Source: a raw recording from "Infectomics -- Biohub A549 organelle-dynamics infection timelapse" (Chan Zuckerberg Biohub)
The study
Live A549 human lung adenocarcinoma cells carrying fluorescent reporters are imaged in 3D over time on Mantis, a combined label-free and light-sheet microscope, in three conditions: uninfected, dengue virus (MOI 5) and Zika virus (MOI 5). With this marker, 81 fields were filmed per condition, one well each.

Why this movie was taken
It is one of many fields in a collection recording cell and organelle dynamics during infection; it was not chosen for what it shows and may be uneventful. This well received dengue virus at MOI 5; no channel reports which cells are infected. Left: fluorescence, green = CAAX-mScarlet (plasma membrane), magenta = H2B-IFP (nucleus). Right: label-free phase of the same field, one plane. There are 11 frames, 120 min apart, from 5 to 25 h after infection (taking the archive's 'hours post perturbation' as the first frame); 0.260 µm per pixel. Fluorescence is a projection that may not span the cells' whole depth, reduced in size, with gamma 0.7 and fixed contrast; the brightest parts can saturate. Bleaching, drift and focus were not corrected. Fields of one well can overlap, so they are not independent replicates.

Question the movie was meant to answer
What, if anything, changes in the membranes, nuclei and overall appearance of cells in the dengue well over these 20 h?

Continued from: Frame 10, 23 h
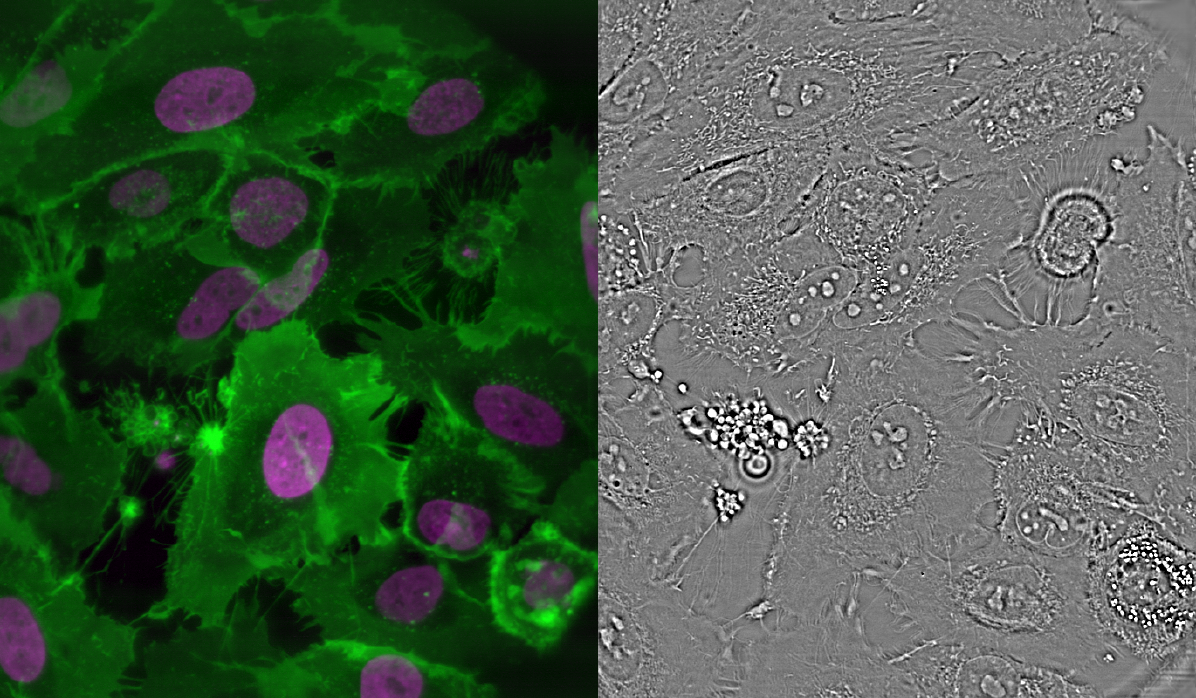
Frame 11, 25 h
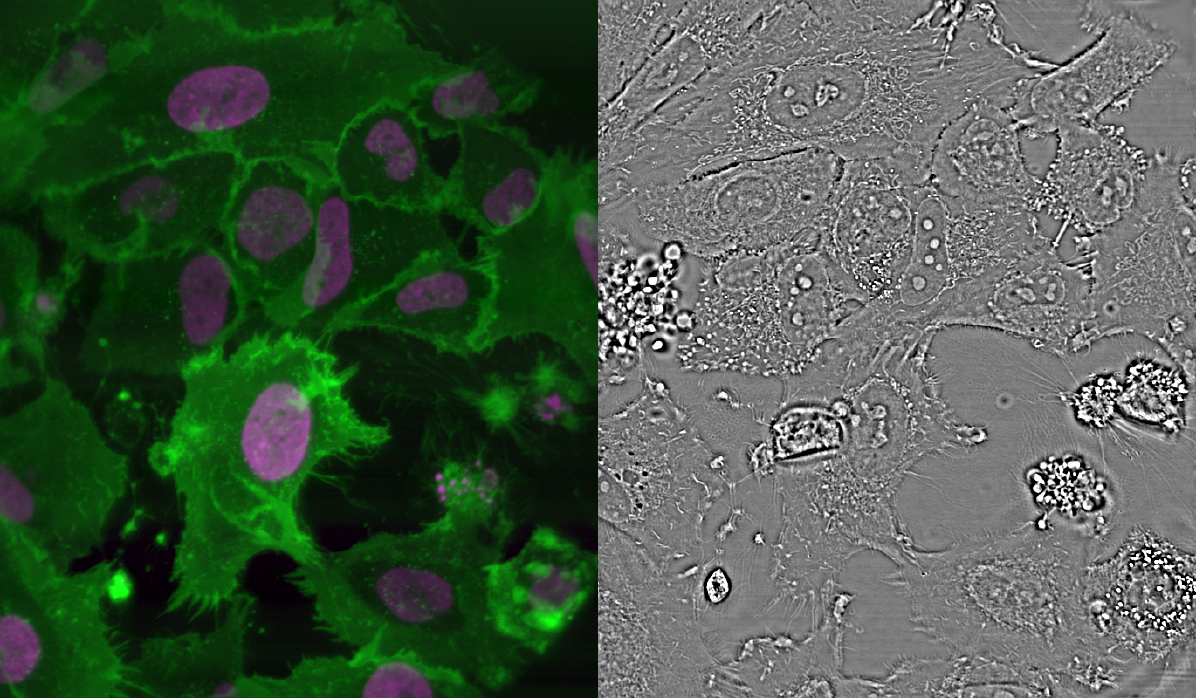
Death has spread: at least two more cells right of centre have probably died since 23 h. Two flat nuclei there are gone, replaced by shrunken, refractile blebbing bodies, one holding a cluster of bright H2B spheres, the fragmented nucleus expected of apoptosis. A large bare gap is left, where the central cell's lamella has retracted into spiky ruffles, probably after losing its neighbours' anchorage.

At the left edge a bleb mass with a small H2B body now occupies the place of a flat nucleus, most likely a further death. The earlier corpse moving there is less likely, since a refractile body still adheres to the central cell's left side, near where it lay. That body may be debris being engulfed.

The rounded upper-right cell is no longer there. Three flat interphase nuclei now lie around its place, so mitosis is likelier than death, with two probably daughters and one a migrant; the pairing is uncertain.

The granular cell still has not died. Three uninfected fields from another well, filmed on the same schedule, show no such blebbing corpses by 25 h, which favours an effect of infection. In other work, dengue-induced death of A549 cells became prominent only at 48 h [PMC3817122]. Without an infection marker, a difference between wells or light damage remains possible.

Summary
A549 cells form a sheet held together by adhesion and moved by actomyosin traction, so each cell's shape depends on its neighbours. From 5 to 13 h, cells crawled and spread until most gaps closed. A probable division between 7 and 9 h produced paired nuclei that together held about as much H2B as the single one before, then enlarged and became smoother by 13 h. From 15 to 21 h, the sheet kept trading contacts, and nuclei narrowed, bent or compacted. Two compacted nuclei re-expanded, at 17 and 21 h, so compaction alone did not mean immediate death.

The pattern then changed. At 23 h, a lower-left cell had become CAAX-lined blebs with small H2B bodies, probably by apoptosis. By 25 h, at least two cells right of centre, and most likely one at the left edge, had probably died too, and the sheet had opened as the central survivor retracted. Upper cells stayed flat and attached. An upper-right cell rounded at 23 h and had probably divided by 25 h. The granular cell, already abnormal at 5 h, lasted throughout.

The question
The movie answers the descriptive question, and comparison with other fields answers the dengue question only in part. Membranes mainly rearranged until 21 h (frames 5–21 h), then blebbed and retracted around dying cells (23 and 25 h). Nuclei were deformed, often reversibly, and those of dying cells fragmented or disappeared. H2B dimmed, but it dimmed similarly in uninfected fields, so bleaching is the likeliest cause. Overall, a nearly closed sheet lost cells locally within four hours, while many neighbours looked healthy.

Two other fields of the dengue well also gained blebbing corpses late in the series, while three uninfected fields showed none by 25 h. This favours an effect of infection and makes light damage alone less likely. CAAX in covered areas also fell more from 11 to 25 h in the three dengue fields (about 15–33%) than in the uninfected ones (2–14%), but those ranges nearly touch. Each condition is one well, infected cells are unmarked, and fields are not replicates, so a well difference remains possible. In other work, dengue-induced A549 death became prominent only at 48 h [PMC3817122], so these would be early deaths.

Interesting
1. Deaths were close in time (23–25 h). In space only the two right-hand ones were neighbours; the first lay roughly 80 µm away, with the central cell surviving in between. A death may promote others through lost anchorage or released signals, or cells may share infection or stress. Four deaths cannot show spatial clustering. Compare death positions with random expectation across wells, with a caspase reporter, viral staining and faster imaging.

2. Nuclear deformation sometimes preceded death. The lower-left nucleus narrowed at 17 h and bent at 21 h, with granules nearby. The cell squeezed at 19 h recovered at 21 h, but probably died by 25 h, given its position. This could be early stress or ordinary crowding; confidence is low, since other deformed cells survived. Track nuclear shape against fate blind, with and without myosin inhibition.

3. The mother's branched nucleoli at 7 h gave way to separate ones in its probable daughters by 13 h, which look rounder and sharper from 17 to 25 h; the elongated nucleus at 25 h is probably one of the two. Dengue capsid protein disrupts nucleoli in neurons [PMC5709411], but reassembly after division, normal variation or focus could explain this, and some uninfected nuclei also have compact nucleoli. Confidence is low. Stain fibrillarin and nascent RNA alongside dengue antigen, with uninfected controls.

